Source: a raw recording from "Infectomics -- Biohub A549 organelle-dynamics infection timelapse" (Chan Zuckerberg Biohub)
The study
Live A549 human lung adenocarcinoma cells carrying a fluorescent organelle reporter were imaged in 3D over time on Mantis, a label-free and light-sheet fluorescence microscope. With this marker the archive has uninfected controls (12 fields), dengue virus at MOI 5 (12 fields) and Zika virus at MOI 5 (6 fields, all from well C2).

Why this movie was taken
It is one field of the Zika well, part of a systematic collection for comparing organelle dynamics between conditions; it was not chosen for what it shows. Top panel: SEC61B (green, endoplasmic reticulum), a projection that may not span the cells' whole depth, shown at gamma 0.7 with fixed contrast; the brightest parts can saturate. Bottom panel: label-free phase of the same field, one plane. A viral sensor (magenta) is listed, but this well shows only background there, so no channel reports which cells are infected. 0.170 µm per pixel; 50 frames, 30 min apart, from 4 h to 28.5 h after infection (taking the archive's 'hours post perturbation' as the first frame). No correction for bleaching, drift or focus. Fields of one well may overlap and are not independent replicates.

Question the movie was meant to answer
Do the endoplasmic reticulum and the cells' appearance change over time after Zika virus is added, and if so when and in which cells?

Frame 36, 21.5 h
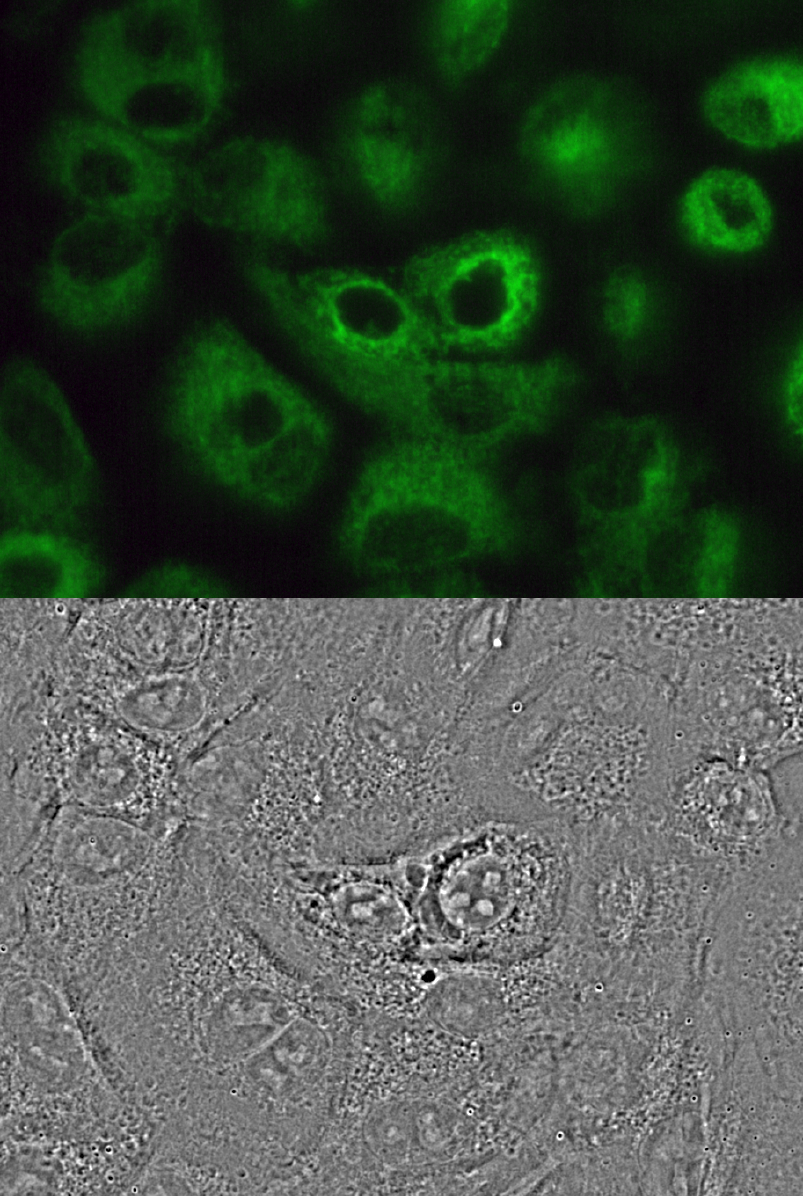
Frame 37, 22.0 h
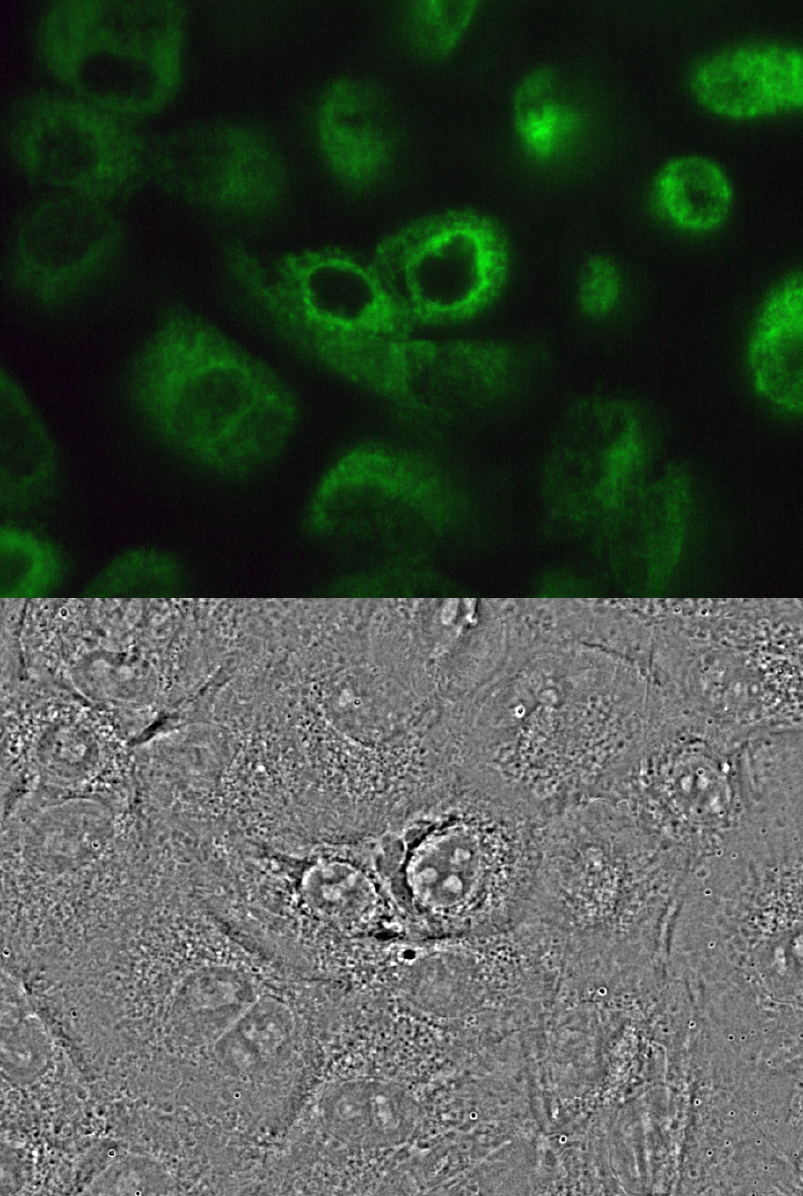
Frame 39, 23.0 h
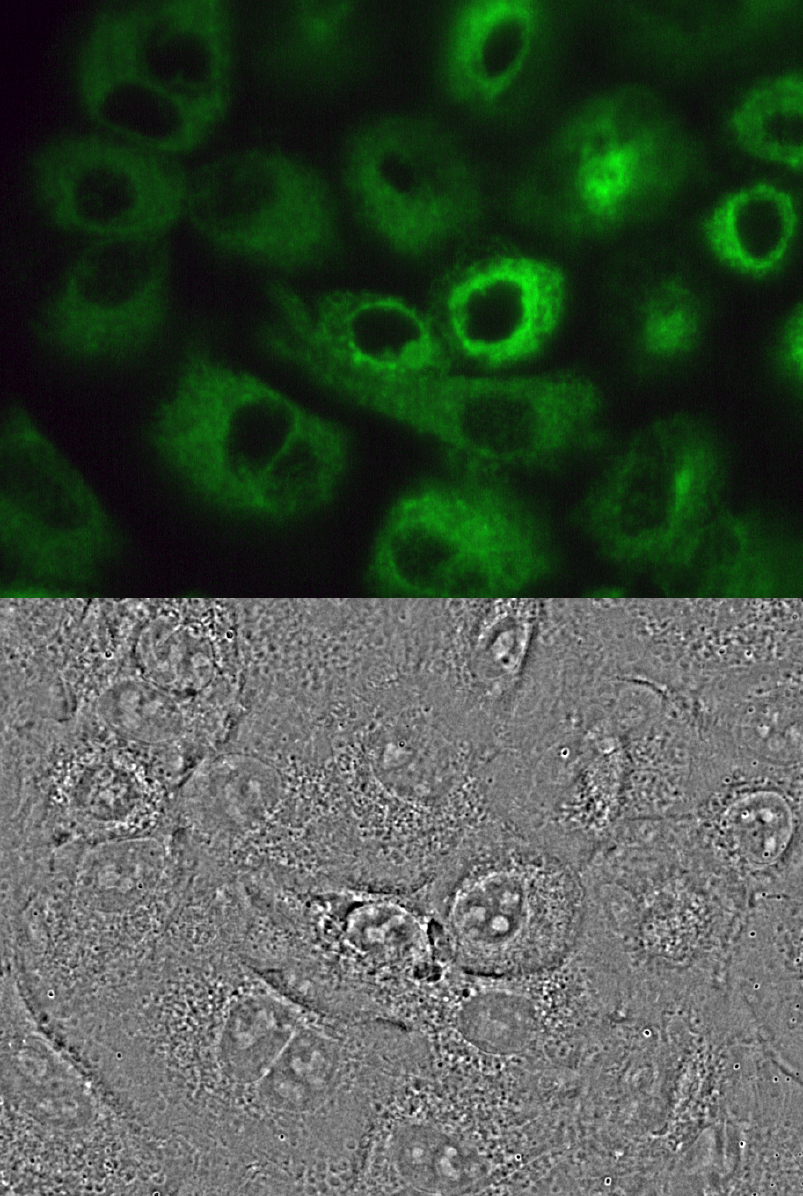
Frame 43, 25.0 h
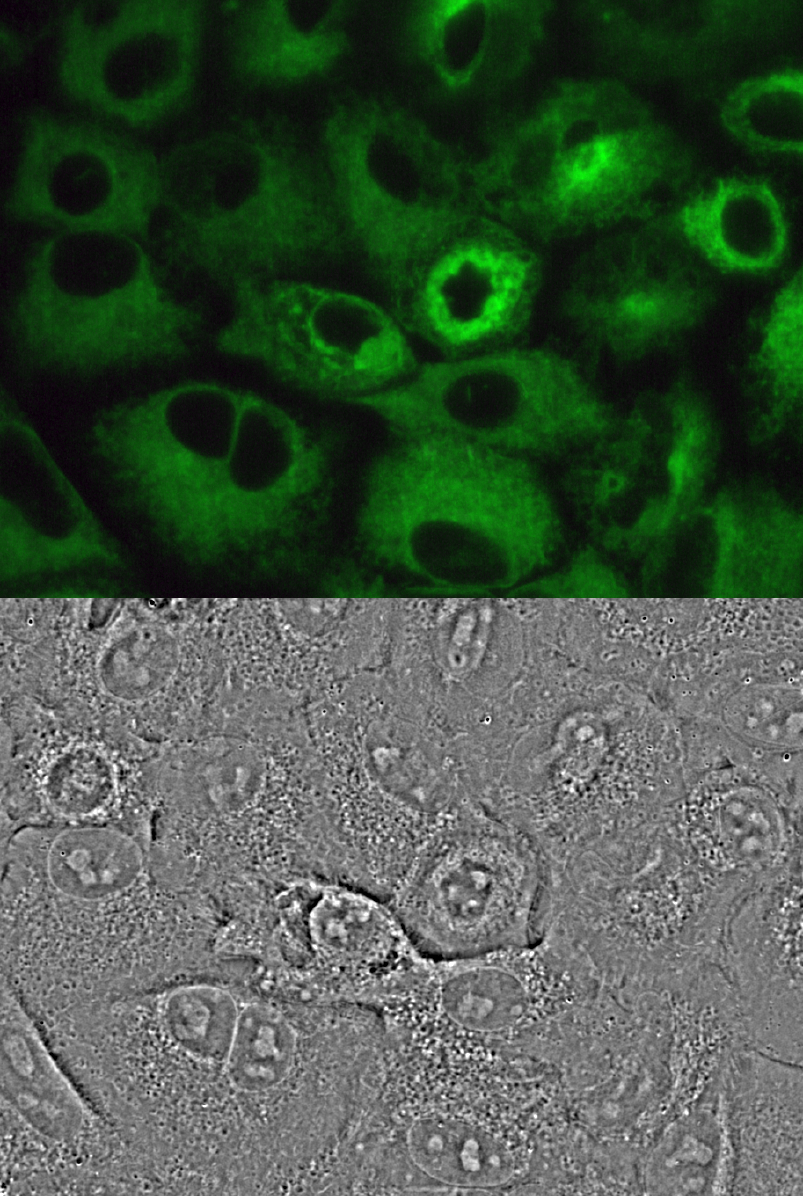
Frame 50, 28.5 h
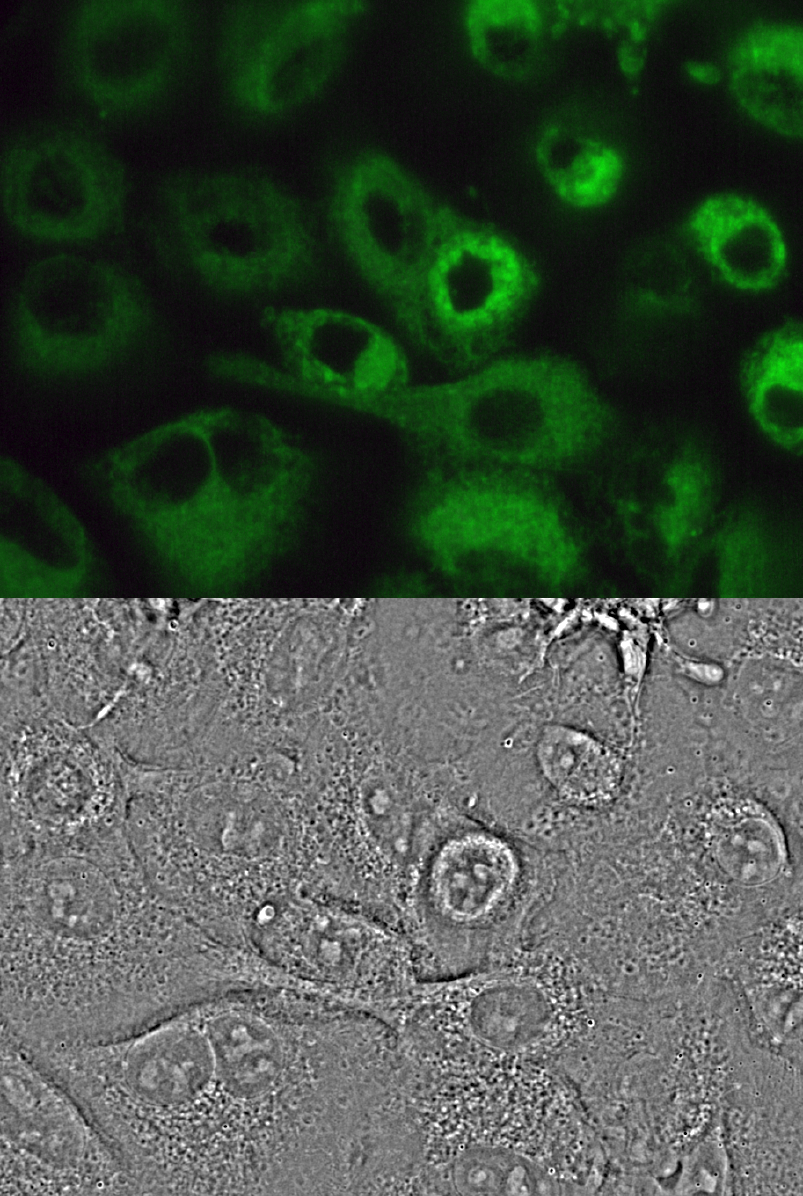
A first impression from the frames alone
A smooth, growing ER domain forms beside one nucleus about 11 h after mitosis. Seen: from 22.0 h an even SEC61B patch appears next to the nucleus, enlarges, bulges against it and persists to 28.5 h through several section shifts, while the rest of that cell's ER looks coarser and sparser. Its texture differs from the broad, grainy, one-sided ER that other daughters carry from mitosis onward. Known from other work: Zika can gather central ER into a dense crescent, and overproduced ER membrane proteins can stack smooth ER. Inference: ER membrane is being moved from the network into a separate, tightly packed domain. This is the change least explained by division or section level, but its cause is open.

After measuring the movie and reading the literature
Dense membrane patch grows beside one cell's nucleus
In a culture given Zika virus, one cell gathers part of its internal membrane network into a smooth, dense patch that roughly doubles in visible area over six hours and presses on the nucleus; it resembles virus replication factories described by others, but nothing here shows that the cell is infected.

What could not be tested comes first: no channel shows infection, no viral RNA or protein was stained, no volume is available, and the two-condition comparison rests on one Zika and one control well.

What is seen, in one cell. In the left daughter of a cell that divided at about 10-11 h, a sharp-edged SEC61B patch lies against one side of the nucleus in 13 of 13 frames from 22.5 to 28.5 h. Its area in the image rises unevenly from 22 to 42 um2, at 2.6 um2/h, 2.4 with a focus term and 1.9 in frames 41-50 alone. It is not saturated. From 24.5 h it is among the smoothest tenth of equally bright regions. The rest of the perinuclear ER dims from about 0.30 to 0.18.

What went against the first reading. A coarser ER mass already dents this nucleus from 17.5-18 h (texture), so 22 h marks compaction or a change of section, not a birth. Focus shifts at frames 36-38. The patch does not get denser; its mean falls late. The projection may not span the cell's depth: a section shift could produce the apparent onset and part of the ring's dimming, and averaging through a thick region could make ER look smoother. It is less able to produce a sharp border and growth through several focus levels.

Does it repeat? In a shuffled gallery, compact bright perinuclear patches were scored in 7 of 69 Zika crops (4 cells, including this one), 2 of 20 dengue (1 cell) and 0 of 63 uninfected. At frame 50 this is 4 of 36 against 0 of 32, p about 0.12: suggestive, not shown. I was not fully blind. The smooth form itself was found only in this cell. Uninfected cells have broad ER masses that dent nuclei too, and an automatic detector did not separate conditions.

Best reading (inference, about 60%): ER concentrating as in a flavivirus replication compartment. That is known. The nearest opened paper, PMC10754076, shows it live in Zika-infected HeLa cells from about 16 h, at 2.25 um2/h, with sparser ER elsewhere; Sec61beta-GFP shows a dsRNA-rich crescent in U87, and EM shows perinuclear factories. Stress whorls or organised smooth ER and an ordinary ER mass remain open.

'Redistribution' is compatible but unproven. What is left as new is a single sister pair with different ER forms, a lead only. No source paper was found.

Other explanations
1) Reporter- or stress-induced organised smooth ER or ER whorls, about 20%. For: even texture; ER whorls contain Sec61 and co-exist with normal ER under strong ER stress; OSER can occur without virus or overexpression. Against: not seen in 0 of 63 uninfected crops though some control cells are brighter than this one; Sec61beta overexpression was reported not to enhance whorls. Virus-caused stress would merge with the main explanation. EM would separate them; not available. 2) Ordinary one-sided or centrosomal ER mass, thick cell part, or section change, about 15%. For: uninfected cells have broad ER caps that dent nuclei; a mass precedes the patch; focus shifts at onset; projecting a thick region can smooth its texture. Against: sharp border, 13 frames at several focus levels, growth remains after a focus term. 3) Overlapping neighbour or engulfed debris, about 5%. For: a dark ball in phase lies near the cell in frames 26-37 and is lost as the patch appears. Against: the ball is outside the cell's outline and shows no SEC61B of its own; the patch grows within the cell and follows its nucleus.

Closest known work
Nearest: PMC10754076 (opened; passages). Live super-resolution imaging of Zika-infected HeLa cells: ER clusters from about 16 hpi grow, merge and converge as dense perinuclear main replication compartments with dsRNA and NS proteins; remaining ER sparser; dengue similar. Same: ER patch by the nucleus, timing, growth rate, thinning elsewhere. Differs: HeLa, another ER reporter, virus markers shown; here A549, one cell, infection unproven, no merging seen, division earlier in the movie. What is left as new: only the cell type and microscope, and one sister pair that differs. PMC7708840 (opened): Sec61beta-GFP in Zika-infected U87 cells, dense dsRNA-rich central ER crescent at 48 h; same marker and place, fixed cells. PMC5915449 (opened): perinuclear Zika factories from 12 h in Vero, of convoluted membranes; reports none for dengue-2, unlike PMC10754076. PMC8026990 (opened): Sec61-positive ER whorls under ER stress, no virus. PMC2737311 (opened): OSER, also without overexpression. PMC13517270 (opened for search words; nothing relevant returned). Not opened, abstracts only: PMC8435300, PMC11915877.

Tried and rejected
Contrast-peak detector: dominated by debris and cell edges. Smooth-bright detector: finds this patch (frame 44, score 2.21) but fires on ordinary ER in all conditions, including higher scores in an uninfected field (2.89); no separation of conditions. First nucleus segmentation failed in frames 44-48, redone. Engulfed-debris idea checked on phase. Ratio of own to sister ring (0.66-0.81 before, 0.35-0.50 after) not used, because the sister's ER tightens round its nucleus. Shuffled gallery points toward infected wells but is not significant. Redistribution versus new synthesis cannot be settled without volume.

